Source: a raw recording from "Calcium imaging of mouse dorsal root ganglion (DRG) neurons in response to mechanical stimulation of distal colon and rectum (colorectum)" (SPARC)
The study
The authors image dorsal root ganglia (DRG) ex vivo, still connected to the colorectum, to characterize how colorectal sensory neurons respond to mechanical stimuli (distension, mucosal shear) and chemical stimuli (acidic hypertonic solution, inflammatory soup), and where these neurons lie.

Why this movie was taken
It is one of many recordings made to survey ganglia and stimuli, not chosen for what it shows, and may be uneventful. It shows the T12 DRG of a female mouse, 17.5 weeks, zymosan group (treatment details not given). VGLUT2 sensory neurons express GCaMP6f (brighter when calcium rises); only a small share serve the colon. The stimulus, read from the file name, is fluid flow along the colorectal lining (20-30 ml/min in the record); onset times are not recorded. Top: widefield fluorescence, reduced in size. Bottom: same field, aligned, each spot's rise over baseline relative to its surroundings (black none, white 4%), lightly smoothed in space and time. It hides field-wide changes; focus shifts, movement or debris can light it up, and rings or crescents are probably dust. 175 frames, 0 to 34.8 s, one kept in 12 of 2100, so brief events can be missed. Scale not recorded; the record's pixel size and frame rate do not fit this file.

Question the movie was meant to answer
Does any spot in this ganglion change in calcium signal during the recording with mucosal shear, and if so where and when?

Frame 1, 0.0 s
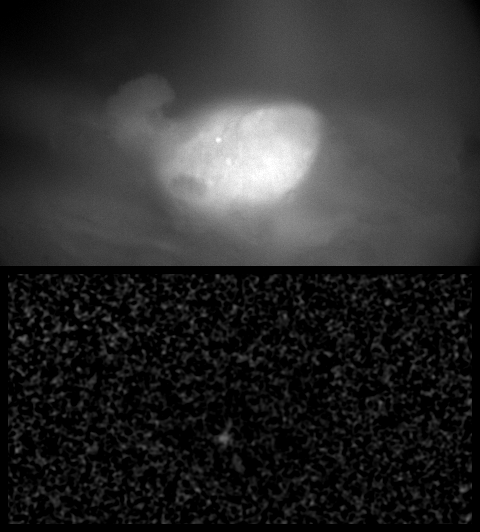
The bright oval is the T12 dorsal root ganglion, packed with cell bodies of sensory neurons, still connected to the colorectum. Each neuron sends one axon branch to the periphery and another toward the spinal cord. In a colorectal afferent, flow along the mucosa can deform the ending and open mechanically gated channels; if it reaches threshold, action potentials travel to the ganglion, where those that invade the cell body open voltage-gated calcium channels and GCaMP6f brightens. Only a few T12 neurons serve the colon, so a response to shear should be sparse. Zymosan can inflame the colon and sensitize afferents in other work, but one recording cannot show that here.

Most of the ganglion appears quiet at this moment: the VGLUT2 neurons blend into a diffuse glow from resting GCaMP6f, out-of-focus cells and probably tissue autofluorescence. One compact spot stands out, probably a neuron with high resting calcium or strong expression, yet it shows no clear rise. A weak rise does lie near a fainter spot in the middle of the ganglion. It could be a neuron already active, with calcium decaying from earlier firing, or a slight tissue shift. Whether flow has begun is unknown, so it cannot yet be tied to shear.

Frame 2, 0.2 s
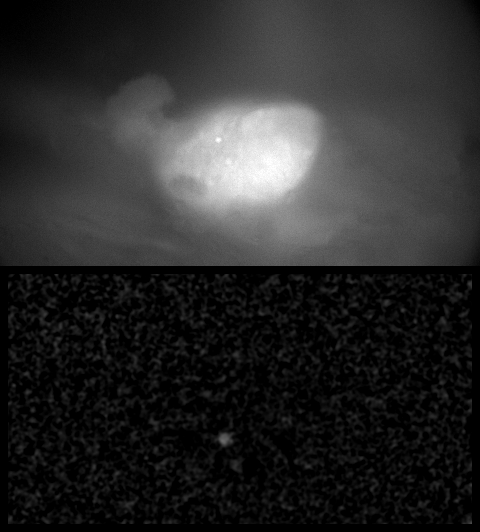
One small site in the middle of the ganglion still holds a signal above its baseline, and this is probably one neuron whose calcium is still raised. The rise stays in place beside the fainter spot and now looks round and compact, as a single cell body would, while the speckle around it fades. That favours a real local source over random noise, although smoothing in time links these two moments and the cleaner outline may come from the lower noise.

The rise has not clearly grown, so there is no sign of a new burst of firing. Calcium left from earlier spikes, or low ongoing firing, would fit, because pumps and buffers need longer than 0.2 s to clear a cell body. A slight focus shift remains possible. The compact bright neuron and the rest of the ganglion show no clear rise, so no response can yet be assigned to shear.

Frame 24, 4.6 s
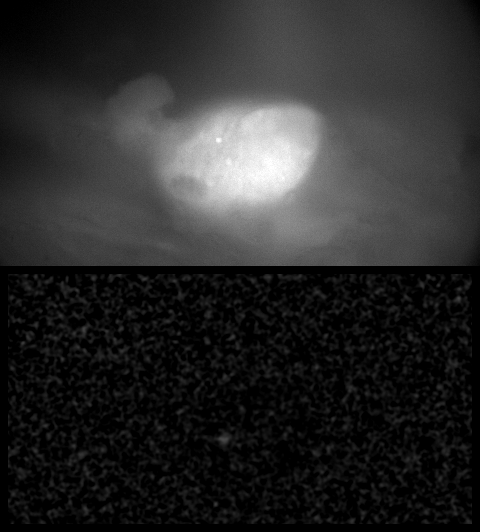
A third neuron, deep in the brightest part of the ganglion, probably starts firing late in this interval. It is indistinguishable from its surroundings until about 3.4 s, then its GCaMP6f signal climbs steadily from 3.6 s to nearly 3% above the local glow at 4.6 s, at a compact fixed site. The rise map barely shows it, so the fluorescence itself is the evidence. A climb lasting a second or more suggests repeated spikes that bring calcium in faster than it is removed, although single spikes cannot be seen here.

The neuron in the middle of the ganglion is losing calcium unevenly. Its signal holds until about 2.0 s, falls to about half by 2.4 s, partly recovers near 3.6 s and is at roughly two thirds of its start at 4.6 s. In colorectal afferent cell bodies GCaMP6f usually returns to baseline within 1 to 2 s of firing (PMC6513768), so this slow fall fits spiking that tapers irregularly better than one finished burst.

The fainter spot between these cells keeps its contrast, so a focus change is an unlikely cause. A weak rise elsewhere in the bright part at about 1.0 to 1.8 s is too close to the noise to call. One neuron fades as another starts, and without the flow onset neither can be assigned to shear.

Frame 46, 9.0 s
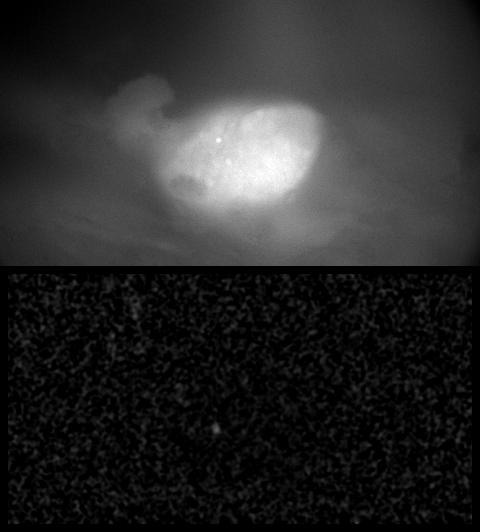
The third neuron, deep in the bright part of the ganglion, completes a calcium transient in this interval. Its signal peaks almost 4% above the local glow between about 5.0 and 6.0 s, then sinks to under 1% by 9.0 s. That fall of about three seconds is longer than the 1 to 2 s GCaMP6f usually takes to recover in these cells (PMC6513768), so its firing probably tapered off rather than stopping at once. A separate compact site between this cell and the first neuron flashes for about half a second around 6.4 s; it could be one brief burst in another neuron, or a passing disturbance.

The first neuron returns to about its resting level: its weak signal persists to about 6.2 s and is lost in the noise from 6.6 s. Then, from about 8.0 s, a second neuron one or two cell bodies away begins to brighten and is clear and compact by 9.0 s.

Paired streaks appear over the tissue outside the ganglion at 6.0 s and return faintly at 9.0 s; their shape suggests movement rather than cells. The ganglion's fixed bright spots keep their contrast throughout, so a focus change does not explain the cells' signals. The neurons act one after another, which fits independent firing but does not exclude different responses to the same flow.

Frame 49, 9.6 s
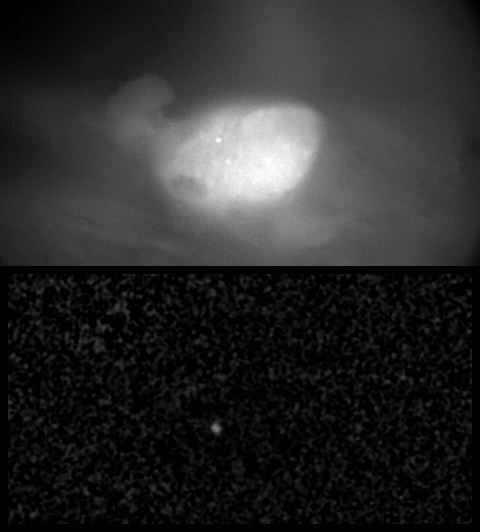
A second neuron, one or two cell bodies from the first, is probably raising its calcium. Its signal continues the climb that began about a second earlier, growing from 9.0 to 9.6 s at a fixed, compact site, as expected if spikes invade one cell body and calcium enters faster than pumps and buffers clear it. Continued firing or GCaMP6f's lag behind a short burst could both give this climb, and smoothing in time makes it look more gradual.

Movement is now a weaker explanation than at 9.0 s. The streaks outside the ganglion fade by 9.4 s, and only diffuse patches are there at 9.6 s, while this signal keeps growing. A shift or focus change should also alter the compact bright neuron and the fainter spot close by, but both keep their contrast.

The rise reaches about 2 to 3% of the local glow, perhaps because out-of-focus light dilutes it. One active cell fits a sparse colonic response, but without the flow onset, spontaneous firing or a non-colonic afferent fits equally well.

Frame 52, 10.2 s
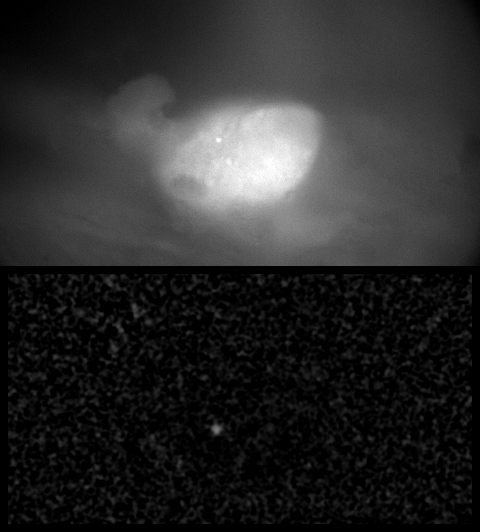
The second neuron is probably holding its calcium at a raised level, with entry and removal now roughly in balance. After the climb from 9.0 to 9.6 s, its signal stays compact and fixed through 10.2 s and changes little, apart from a slight strengthening around 9.8 to 10.0 s that is close to the flicker. Continued low-rate firing would sustain such a plateau. A single short burst that has ended could look the same, because GCaMP6f and calcium clearance in a large sensory cell body are slow compared with 0.6 s. A clear decay, or another upward step, would help separate these.

Faint patches over the tissue beside the ganglion come and go, probably from small movements, but the neuron's signal does not follow them. The fainter spot nearby keeps its contrast, which also argues against a focus change. The compact bright neuron, the first neuron and the third neuron show no new rise, so any fresh activity remains confined to one cell and its link to shear is still untested.

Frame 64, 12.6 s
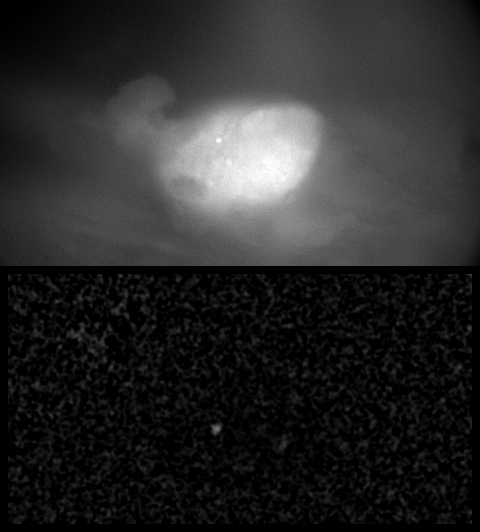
The third neuron, deep in the bright part of the ganglion, abruptly raises its calcium again, while the second neuron keeps firing. Between about 11.0 and 11.6 s the third neuron's signal jumps from under 2% to about 4.6% above the local glow, at the same small site as its earlier transient, and it stays there through 12.6 s. This is a larger and faster rise than the first, so a stronger or more regular discharge is likely, though no single spikes are resolved. The rise map shows it only as a faint trace, probably because its baseline takes in this cell's long elevation. The rest of the ganglion does not change with the jump, which argues against a shift in focus.

The second neuron's signal strengthens slightly to a broad maximum around 10.8 to 12.0 s and is dimmer at 12.6 s, always compact and in place. GCaMP6f in these cells usually recovers within 1 to 2 s (PMC6513768), so a level held this long favours repeated spikes over a single short burst, if the file's timing is right.

Two neurons are now active together, but their rises begin about three seconds apart. Sustained discharge would fit ongoing shear, and equally spontaneous firing.

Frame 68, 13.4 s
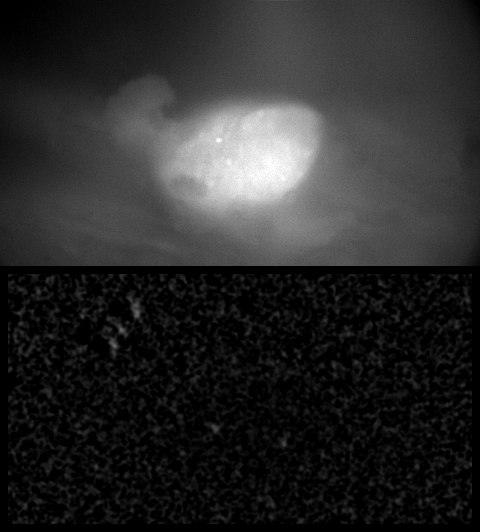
The second neuron is probably clearing its calcium while the third keeps its calcium high. The second neuron's signal falls at a fixed site from 12.6 s to 13.4 s, so pumps and buffers now remove more calcium than spikes bring in, which suggests that its firing has slowed. A rise remains, so the cell is not yet back at baseline.

The third neuron, over its small spot deep in the bright part of the ganglion, holds about 4.5 to 5% above the level from which it started. Calcium left over from one burst would already be falling, since the indicator usually recovers within 1 to 2 s in such cells (PMC6513768), so continued firing is the likelier cause. A cell with impaired calcium clearance would also hold a plateau.

Ragged streaks appear outside the ganglion, near the adjoining out-of-focus tissue, at 13.4 s. They are probably movement, and the second neuron's decline began before them. If flow is continuing, the second cell may be adapting while the third does not, but two independent spontaneous discharges fit equally well.

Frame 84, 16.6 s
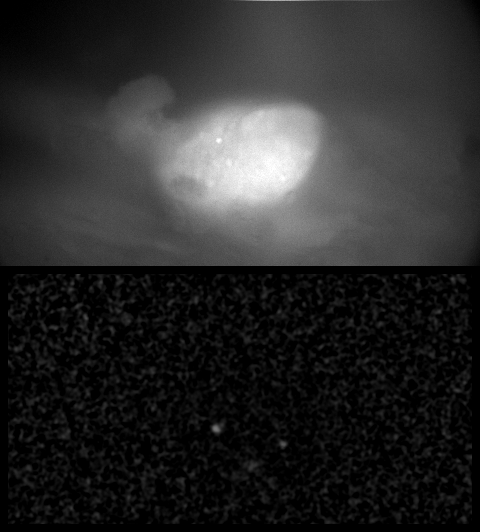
The second neuron has probably begun a new bout of firing. Its calcium signal sinks to about a quarter of its peak at 14.8 s, without quite reaching baseline, then climbs again at the same compact site from about 15.2 s through 16.6 s. A cell that is merely emptying its calcium should not rebound, so renewed spikes likely let calcium in faster than pumps and buffers remove it.

The streaks near the adjoining tissue are gone by 14.4 s, before this rise, and the ganglion's fixed spots keep nearly the same contrast, so neither movement nor refocusing is a likely cause.

The third neuron stays near 5% above its starting level throughout, unaffected by the second neuron's dip and return, so the two cells behave independently. A faint, diffuse rise begins near the ganglion's edge at about 16.4 s and could be another neuron, blurred because it lies out of focus. Repeated bouts in one cell and a plateau in another fit irregular spontaneous firing or different sensitivities to the same mechanical drive.

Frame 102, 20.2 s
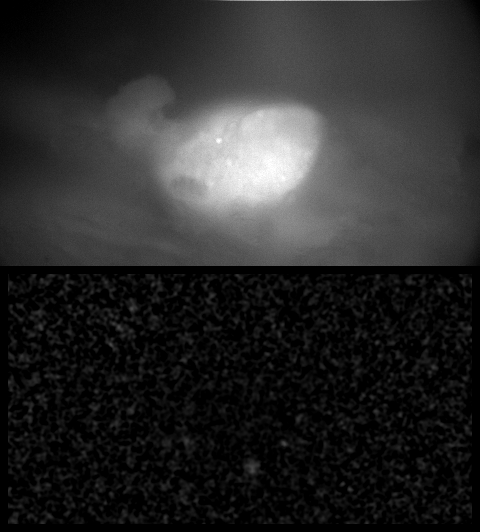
The second neuron has probably ended its second bout of firing. Its signal peaks near 17 s, falls through 17.8 and 18.4 s, and is close to the noise by 19.8 s. That decline takes nearly three seconds, like the one after the first bout and longer than the 1 to 2 s GCaMP6f usually needs in these cells (PMC6513768), so in both cases the spikes probably thinned out rather than stopping together.

The diffuse rise near the ganglion's edge reaches its full size, about 1%, by 17.6 s and then stays nearly level. A rise completed in about a second is too quick for the ganglion's slow drift, which favours an out-of-focus neuron that has begun to fire. The third neuron remains about 4.5 to 5% above its starting level.

Weaker rises appear near the opposite margin from about 18.2 s and briefly toward the far end of the ganglion near 19.4 s; both are too small to call neurons. Faint streaks return over the adjoining tissue from 19.6 s, probably movement. These separate time courses do not suggest a synchronized shear response.

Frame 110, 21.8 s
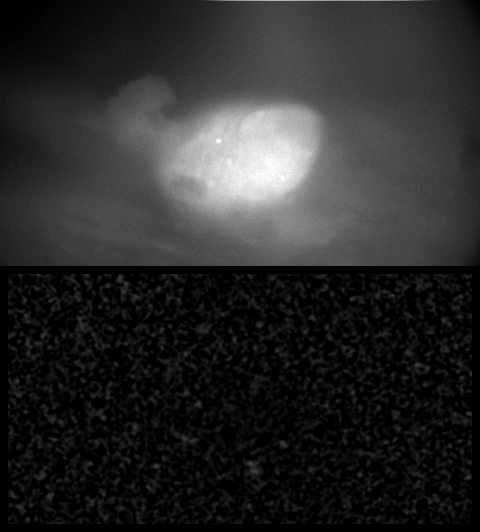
Two sites keep their calcium raised through this interval: the third neuron, about 4.5% above its starting level, and the neuron suspected near the ganglion's edge, at nearly 1%. Neither shows a clear fall. Steady levels of this kind fit continued firing in which calcium entry matches removal, although the edge site's blur leaves its identity less certain.

The second neuron shows only a small rise around 20.8 to 21.6 s, about a third of its second bout, perhaps a few stray spikes. A faint rise also lies near the dark patch around 20.4 to 21.0 s, too weak to call a neuron.

The streaks over the adjoining tissue fade by 20.8 s, flare again at 21.2 s and are gone by 21.6 s, but no neuron follows them, which weakens quick movement as the cause of the raised signals. The cells keep different time courses, again suggesting independent activity rather than a shared response. Nothing here marks the start or end of flow.

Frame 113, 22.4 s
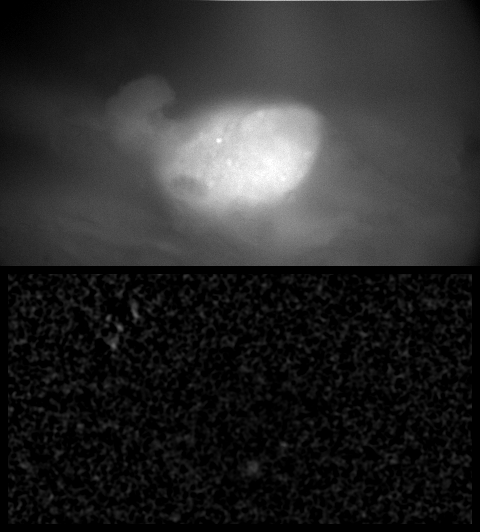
The third neuron and the neuron suspected near the ganglion's edge both keep their raised calcium through 22.4 s, without a clear climb or fall. The third holds about 4 to 5% above its starting level, and the edge site nearly 1%. Continued firing balanced by calcium removal would hold them there. Slow clearance is less likely for the third neuron, because its signal has stayed high far longer than GCaMP6f usually takes to recover (PMC6513768).

Streaks reappear at 22.2 s beside the adjoining out-of-focus tissue and last to 22.4 s. Their elongated shapes outside the ganglion suggest movement, and neither of these sites flares with them.

The second neuron's small rise fades by 22.4 s. No neuron begins a clear response here, so nothing new can be tied to shear.

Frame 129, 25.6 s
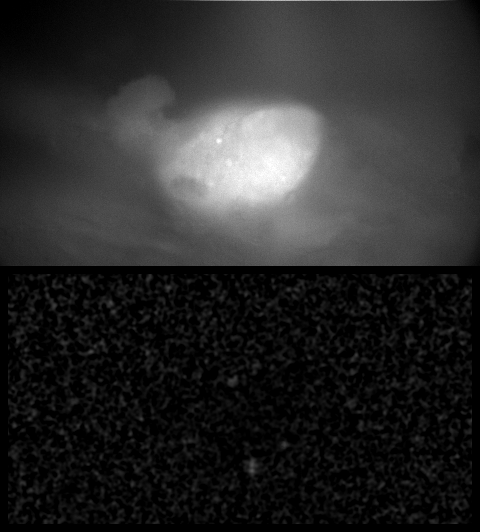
The third neuron and the neuron suspected near the ganglion's edge continue at raised calcium, about 4.5% and 1% above their starting levels. The edge site varies only within the flicker, with slightly stronger moments near 23.6 and 25.0 s. Levels held this long need continued calcium entry, so sustained low-rate firing fits both better than one burst being cleared. The streaks beside the adjoining tissue are gone by 24.0 s, so brief movement there cannot sustain either signal.

A small rise appears near the opposite margin from about 24.4 s and is still present at 25.6 s, and a weak one comes and goes beside the dark patch; neither is strong enough to call a neuron.

The first and second neurons stay quiet in the middle of the ganglion. The ganglion's fixed spots keep their contrast, so this silence is not a loss of focus. No synchronized shear response appears.

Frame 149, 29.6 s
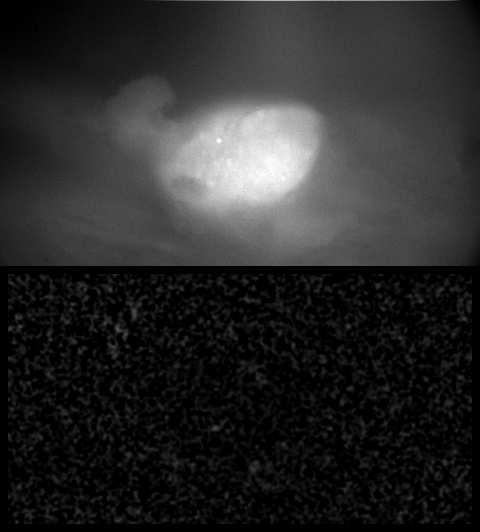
The second neuron probably fires a third, weaker bout. Its site in the middle of the ganglion rises from about 26.4 s to 27.0 s, dips near 27.8 s, and rises again to a maximum near 29 s before easing. The signal lies at the same place as the two earlier bouts and reaches roughly half their height, as expected if the same cell fires fewer or more scattered spikes. The fainter spot nearby keeps its contrast, so refocusing is an unlikely cause.

The third neuron still holds more than 4% above its starting level. The neuron suspected near the ganglion's edge holds until about 28.6 s and is slightly weaker by 29.6 s, a change little larger than the flicker. Streaks appear above the adjoining tissue at 29.6 s, probably movement, after the second neuron's rise.

A site beside the dark patch rises from about 25.8 to 28.2 s, strongest near 26.2 s. It could be another neuron, but slow drift beside that dark border could also produce it. The rise at the opposite margin fades by about 28.2 s. These staggered changes suggest no common shear drive.

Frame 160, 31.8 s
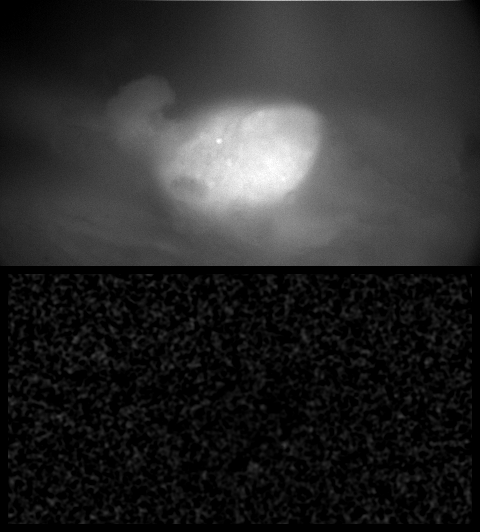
The second neuron lets its third bout die away while the third neuron stays active. The second neuron's signal shrinks after 30.0 s, lingers faintly to about 31.4 s and is in the noise by 31.8 s, as expected if its scattered spikes stop and pumps clear the calcium. The third neuron remains about 4% above its starting level, more than 20 s after it jumped, so it is far from rest.

The neuron suspected near the ganglion's edge stays weakly raised in place through 31.8 s, fitting occasional spikes, slow clearance or a small contribution from drift at the edge. A faint rise near the opposite margin appears at about 29.8 s and is fading by 31.8 s; it is too weak to call a neuron.

Streaks over the adjoining tissue nearly vanish at 30.0 s, flare at 30.4 s and return faintly at 31.4 s. They have recurred roughly once a second through the recording, so this is probably a rhythmic small movement, perhaps from a pump, and no neuron's signal follows it.

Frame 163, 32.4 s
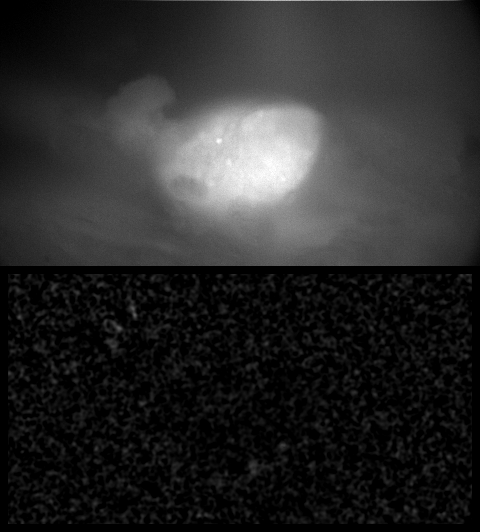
No neuron starts a clear response here, and the third neuron simply keeps its raised calcium. It stays more than 4% above its starting level from 31.8 to 32.4 s, with changes no larger than the flicker, so calcium entry and removal are probably still balanced. The neuron suspected near the ganglion's edge also keeps a faint rise in place without a clear climb or fall; occasional spikes would hold it there, but so could a fixed offset from slow drift at the sloping edge. The first, second and compact bright neurons stay quiet.

At 32.4 s a small ring and short streaks appear abruptly beside the adjoining out-of-focus tissue, where there was only noise at 32.2 s. Their shape and position outside the ganglion suggest moving tissue or debris rather than calcium in cells. No neuron brightens with them, so they give no evidence of a response to shear.

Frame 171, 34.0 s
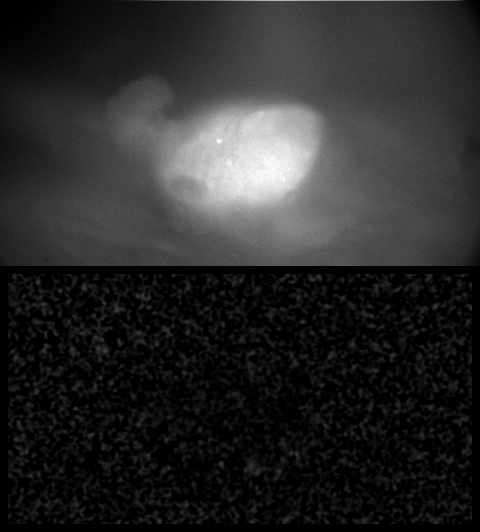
The third neuron still holds its calcium more than 4% above its starting level, while the rest of the ganglion stays near rest. The neuron suspected near the edge is weakly raised at 32.6 to 33.2 s, a little fainter at 33.4 to 33.8 s, and diffuse at 34.0 s. Pumps and buffers would produce a slow loss if its occasional spikes had thinned out, but the change is no larger than the flicker, so it does not show that the cell has cleared its calcium.

The first, second and compact bright neurons show no rise. The second neuron's silence beside the third's steady plateau again suggests independent activity.

The ring and streaks outside the ganglion last to 32.6 s and are gone by 33.0 s, with only faint traces later. Their abrupt loss fits movement, and no neuron changes with them. Neither the second neuron's bouts nor the third's plateau has a demonstrated link to shear.

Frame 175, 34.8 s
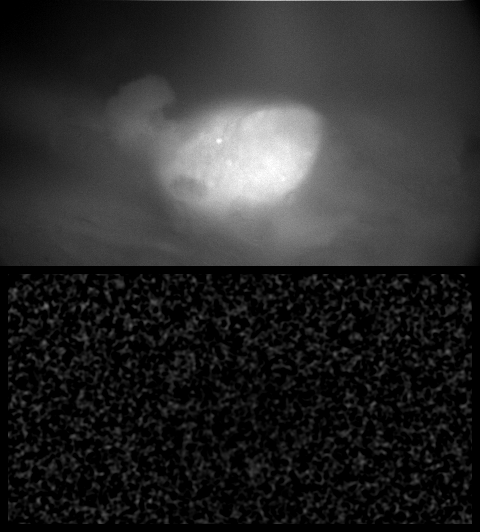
The recording ends with the third neuron still holding its calcium more than 4% above its starting level and no neuron starting a new response. The neuron suspected near the edge stays faintly raised and looks slightly more compact at 34.2 to 34.4 s. It is barely distinguishable at 34.8 s, but the noise is higher there, probably because smoothing has fewer frames at the end, so this cannot be read as clearance. Streaks over the adjoining tissue at 34.4 to 34.6 s are probably movement, and no neuron follows them.

Across the recording, the third neuron gives the largest change, with a transient from about 3.6 to 9 s and an abrupt rise at 11.0 to 11.6 s that never returns to baseline. The second neuron shows two clear bouts, from about 8 to 15 s and 15 to 20 s, and a weaker one from about 26 to 31 s. Repeated spiking is the likeliest cause in both cells. The edge site's rise at 16.4 s is less certain. Without the flow onset or proof that any of them serves the colon, shear-evoked and spontaneous firing cannot be separated.

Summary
The T12 ganglion holds sensory cell bodies, few of which serve the distal colon (PMC11263295). When spikes invade a cell body, calcium enters and GCaMP6f brightens; pumps and buffers then restore rest. Most of the ganglion stayed near rest, but a few sites changed, each on its own schedule. A first neuron, beside the fainter central spot, began raised and faded by about 6.6 s. A third neuron, deep in the brightest part, brightened from 3.6 s to nearly 4% over the local glow at 5 to 6 s, sank by 9 s, jumped to about 4.6% between 11.0 and 11.6 s and stayed high to the end. A second neuron, one or two cell bodies from the first, rose from about 8 s, peaked at 10.8 to 12.0 s, fell to about a quarter by 14.8 s, peaked again near 17 s, faded by about 20 s, and fired a weaker bout from about 26 to 31 s. A blurred site near the edge rose within about a second at 16.4 s and lingered at 1% or less. The compact bright neuron stayed quiet.

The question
The movie answers this partly. Yes, several spots change. The largest change is in the third neuron: it is absent from the fluorescence at 0 to 3 s, visible at 5 to 6 s, nearly gone at 9 to 10 s and present from 11.6 s onward. The rise map understates it, probably because its baseline takes in the long elevation. The second neuron is the clearest site in the map, compact at 9.6 s and gone by 20.2 s. The first neuron's onset was missed. Fixed spots in the ganglion keep their contrast, so refocusing is an unlikely cause for these three cells. Whether shear caused any of the changes is not answered: the flow onset and the cells' targets are unknown, and the sites do not rise together. The streaks over the neighbouring tissue recur about once a second in this recording and also in a distension recording of the same layer, so they do not mark the flow.

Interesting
1. The third neuron makes one transient and then, two seconds after it ends, a step that lasts more than 20 s. GCaMP6f in colorectal cell bodies usually recovers within 1 to 2 s (PMC6513768), so a plateau this long probably means sustained firing, perhaps a slowly adapting response to flow or spontaneous discharge. Impaired calcium clearance is an alternative. I am confident of the change and unsure of its cause. Full-rate imaging with timed flow steps and sodium channel block would separate these.

2. The second neuron fires in three bouts of decreasing size. This could be spontaneous bursting, perhaps sensitized by zymosan, or adaptation to fluctuating flow. Recordings with and without timed flow, in zymosan and saline mice, would test this.

3. The first neuron's site is also active in a distension recording of the same layer, at about 20 to 29 s. It may be one afferent that responds to several stimuli, or one that fires spontaneously; my confidence is low. Retrograde tracing from the colon and repeated trials of each stimulus would tell which.

